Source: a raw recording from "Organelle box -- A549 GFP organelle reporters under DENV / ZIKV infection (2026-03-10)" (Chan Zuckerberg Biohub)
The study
Live human A549 lung adenocarcinoma cells, each well carrying one GFP-tagged organelle marker, were imaged in 3D every 6 h on a spinning-disk confocal, in two uninfected wells, a dengue virus well and a Zika virus well. The collection lets organelle and cell appearance be compared across conditions. Nobody chose this recording for what it shows, and it may be uneventful.

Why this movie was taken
It is one of 8 NPM1 fields from the dengue well (C1). Left, GFP-tagged NPM1, a nucleolus marker, as the archive's maximum projection, which may not span the whole cell depth (gamma 0.7, fixed contrast; brightest parts can saturate). Right, label-free phase, one plane, reconstructed from brightfield. Scale 0.353 µm per pixel. Four frames, at 0, 6, 12 and 18 h after the first; filming began a few hours after virus was added, exact delay and dose not given. The caption says "Frames with no cells in focus, shown black: 2"; whether this is a count or a frame number is unclear. No channel shows which cells are infected. Cells can move, divide or detach unseen between frames. No bleaching, drift or focus correction was added. Fields of one well may overlap and are not independent replicates.

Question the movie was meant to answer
In a well given dengue virus, do the NPM1 signal and the cells' number, shape or texture change over 18 h, and if so how?

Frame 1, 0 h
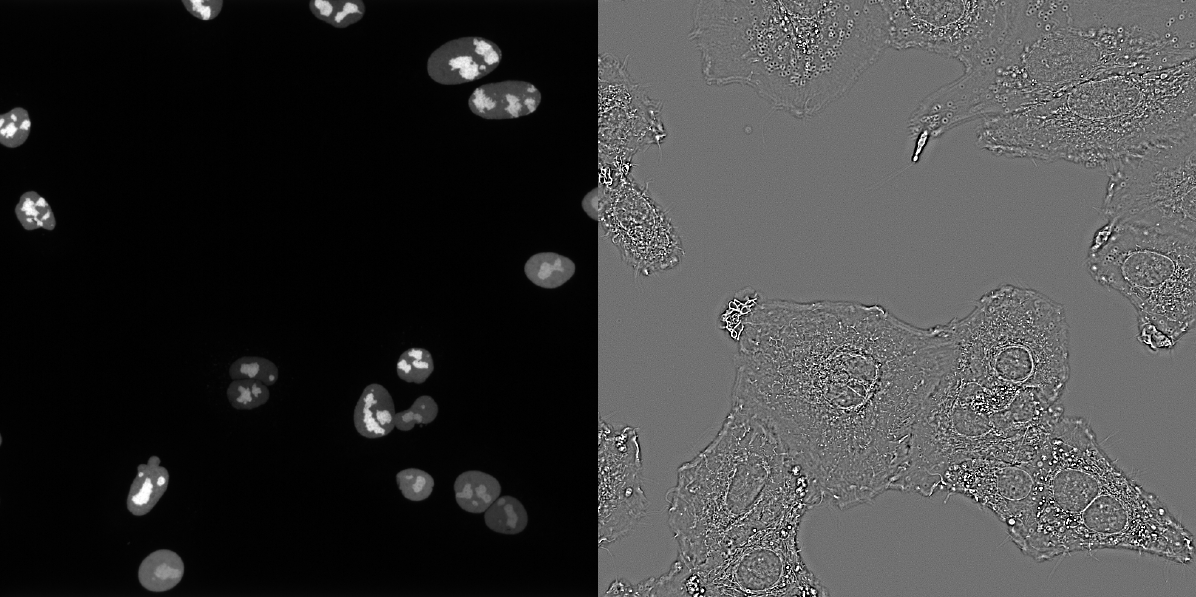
These A549 cells are building ribosomes in their nucleoli, condensates that assemble around ribosomal DNA as RNA polymerase I transcribes it. NPM1 is known from other work to form pentamers that bind ribosomal RNA and proteins, concentrating in the outer granular layer while exchanging with a nucleoplasmic pool. Losing that enrichment can signal nucleolar stress. Dengue copies its RNA on ER membranes in the cytoplasm, but its capsid and NS5 proteins can enter the nucleus, and capsid can reach nucleoli. The movie therefore asks whether nucleoli or cell health change as infection may proceed.

Most nuclei now hold one to several irregular, lobed, NPM1-rich nucleoli over a dimmer nucleoplasm, which suggests active, intact nucleoli. The cells already differ: a few nuclei, including one near the right edge, show weak nucleolar enrichment over a relatively strong nucleoplasmic pool, perhaps from differences in expression, cell-cycle stage or stress. Some nuclei are misshapen, one carrying small buds and one constricted, and the large central cell appears binucleate; tumour lines often show such irregularities, so they are not evidence of infection. In phase, the cells lie flat and spread in sparse islands, some with perinuclear granules, and none is clearly rounded up. This frame follows virus addition, so it is not an uninfected baseline.

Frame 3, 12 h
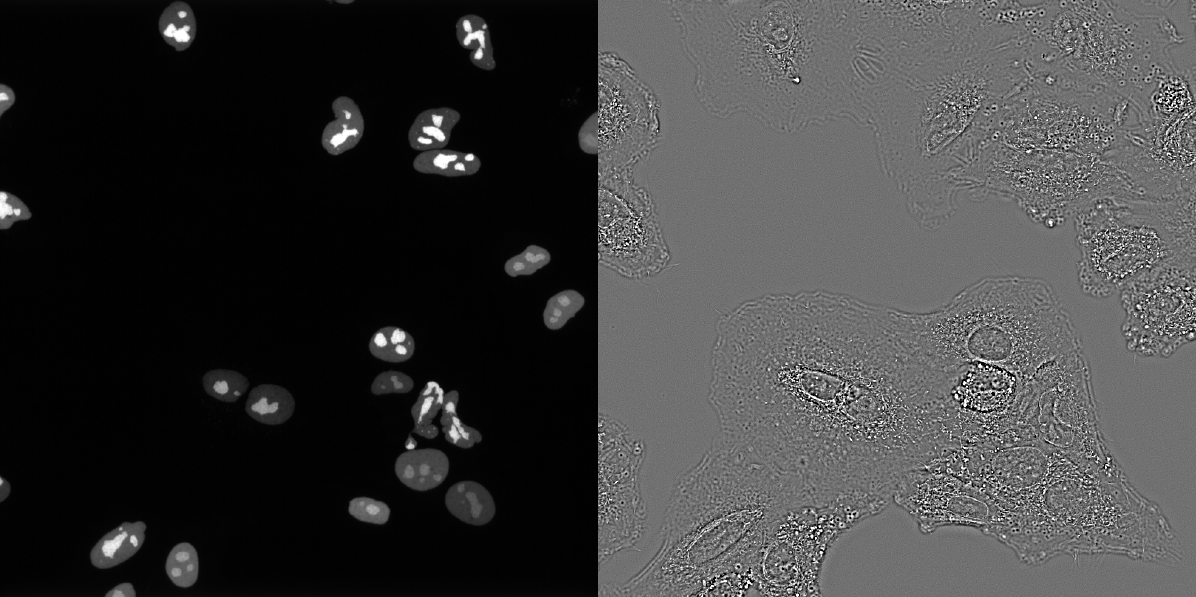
The infected well's cells are still spreading and probably dividing, and most keep making nucleoli; I see no field-wide loss of NPM1 enrichment. The weakly enriched cell near the right edge has probably divided: two smaller neighbours with the same weak nucleoli now occupy its place. If so, that state did not block mitosis, and its inheritance fits cell-specific expression better than acute stress. The large bright nucleus in the central cluster may likewise have given rise to two ragged, elongated nuclei. A small NPM1-rich fragment hangs from one of them by a thin NPM1-positive thread, consistent with faulty chromosome segregation, though 12 unseen hours leave their lineage uncertain.

The two central nuclei still share one spread cell, supporting binucleation. Cells from the upper island have advanced into the gap, and several of their nucleoli look brighter, more compact and smoother. Fusion or lower ribosomal transcription could do this, but these may be different nuclei: the two of about 300 and 350 µm² present at 0 h have no equal now, and the island's fully visible nuclei measure about 185-225 µm², so some may be daughters. Saturation hides internal detail. One dim-nucleus cell in the lower island and several at right look compact and granular, possibly from stress, crowding or recent division; infection cannot be assigned.

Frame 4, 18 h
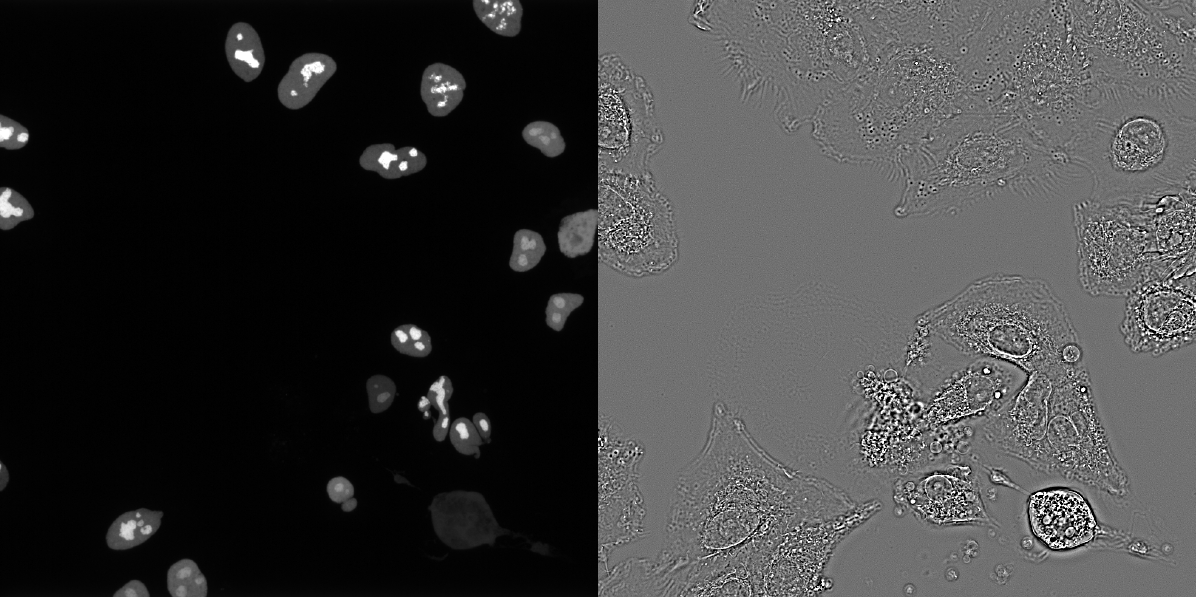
Cell death and contraction now dominate the lower island, while most nuclei elsewhere keep NPM1-rich nucleoli. The large binucleate cell has probably died: both NPM1-positive nuclei are gone, and a shrunken granular mass with at most faint NPM1 specks lies beside the faint footprint of its former spread area. Nearby, two dim nuclei have been replaced by one rounded cell filled with faint, diffuse NPM1 that reaches into its trailing processes. Its nuclear barrier has therefore probably failed, through either mitotic envelope breakdown or death; no chromosome pattern decides between them. Another neighbour has contracted around a smaller, budding nucleus, suggesting injury. A small rounded cell now sits at the upper island's edge, but its nucleus keeps weak nucleoli, so it has rounded without nucleolar disassembly.

A right-edge nucleus has diffuse NPM1 with dark patches and no nucleoli, and faint NPM1 haze surrounds it. Late prophase, with chromosomes excluding NPM1 as the envelope starts to leak, would fit, but nucleolar stress or injury could too. Two upper-island nuclei hold ragged or fragmented nucleoli, while two others there remain compact and smooth, so the change is cell by cell. The lower island's compact granular cell has spread again, arguing against irreversible injury. Dengue damage is plausible, but infection remains unmarked.

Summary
A549 cells concentrate NPM1 in nucleoli while these build ribosomes, with a dimmer pool in the nucleoplasm; from other work, stress such as UV damage shifts it into the nucleoplasm [PMC3595268], and nucleoli disassemble as mitosis begins [PMC3347620]. At 0 h most nuclei held lobed, NPM1-rich nucleoli, some nuclei were already misshapen or budding, and the cells lay flat in sparse islands. No 6 h frame was usable here, so the next view is 12 h. By then the upper island had spread into the gap, several of its nucleoli looked compact, and one weakly enriched cell at the right had probably divided. The large binucleate cell was still spread.

At 18 h that cell had apparently died, leaving a granular mass, a faint footprint and no NPM1-positive nuclei. A rounded neighbour had diffuse NPM1 through its cell body, and another had contracted around a small, budding nucleus. Meanwhile most surviving nuclei kept their nucleoli, although two in the upper island had become speckled and one at the right edge had none.

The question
The movie answers partly. Changes in the dengue well are visible, but their cause is not. NPM1 stays enriched in most nucleoli: the median nucleolus-to-nucleoplasm ratio is about 5 at 0, 12 and 18 h (approximate, since bright nucleoli saturate), much as in three uninfected fields. Individual nuclei do change, most clearly the speckled and diffuse ones at 18 h. Visible nuclei, including those cut by the edge, rise from roughly 18 to 23 by 12 h and then stay near 22, so growth and movement could mask death. Three uninfected fields also gained nuclei (13 to 22, 14 to 19 and 18 to 20), and I saw no comparable collapse of a spread cell in them. Death with contraction, in the lower island between 12 and 18 h, is therefore this field's clearest difference. Two other fields of the dengue well gained lobed or budding nuclei; one had diminished nucleolar contrast at 18 h, the other kept it. Nothing marks infection, and a few fields from one dengue well cannot separate dengue injury from chance death, faulty division or imaging stress.

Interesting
1. Two nuclei in the upper island have many small NPM1 foci at 18 h. This could reflect nucleolar disassembly before mitosis, reassembly after it, or disturbed RNA polymerase I activity. In an uninfected field, a large nucleus with similarly broken nucleoli was replaced by two nuclei 6 h later, so infection is not needed. Apparent new daughters there still had NPM1 in the cytoplasm, which these two lack, so reassembly is less likely. I am confident of the pattern, not the cause. Imaging every 10 minutes with a DNA dye, plus nascent rRNA labelling and dengue NS3 staining, would separate these.

2. The two dim nuclei at 12 h gave way to one rounded cell with diffuse NPM1 at 18 h. They may have shared one cell that entered mitosis, or a cell may have died with a ruptured nucleus. An uninfected rounded cell has similarly dim, diffuse NPM1 but with a dark bar, probably its metaphase plate; this cell shows only irregular darker areas. Confidence is low. A DNA dye, membrane marker and caspase or propidium iodide reporter would decide.

3. A ragged, elongated nucleus with separate NPM1-positive pieces appears in the central cluster at 12 and 18 h. Its ragged neighbour at 12 h is replaced by a smoother oval nucleus and a small satellite, each with a nucleolus. Cells may survive faulty segregation with rDNA-bearing micronuclei. Confidence is moderate for the abnormal shape, low for its origin. Lobed nuclei also occur in uninfected fields. Lineage imaging, lamin staining and rDNA FISH would test this.

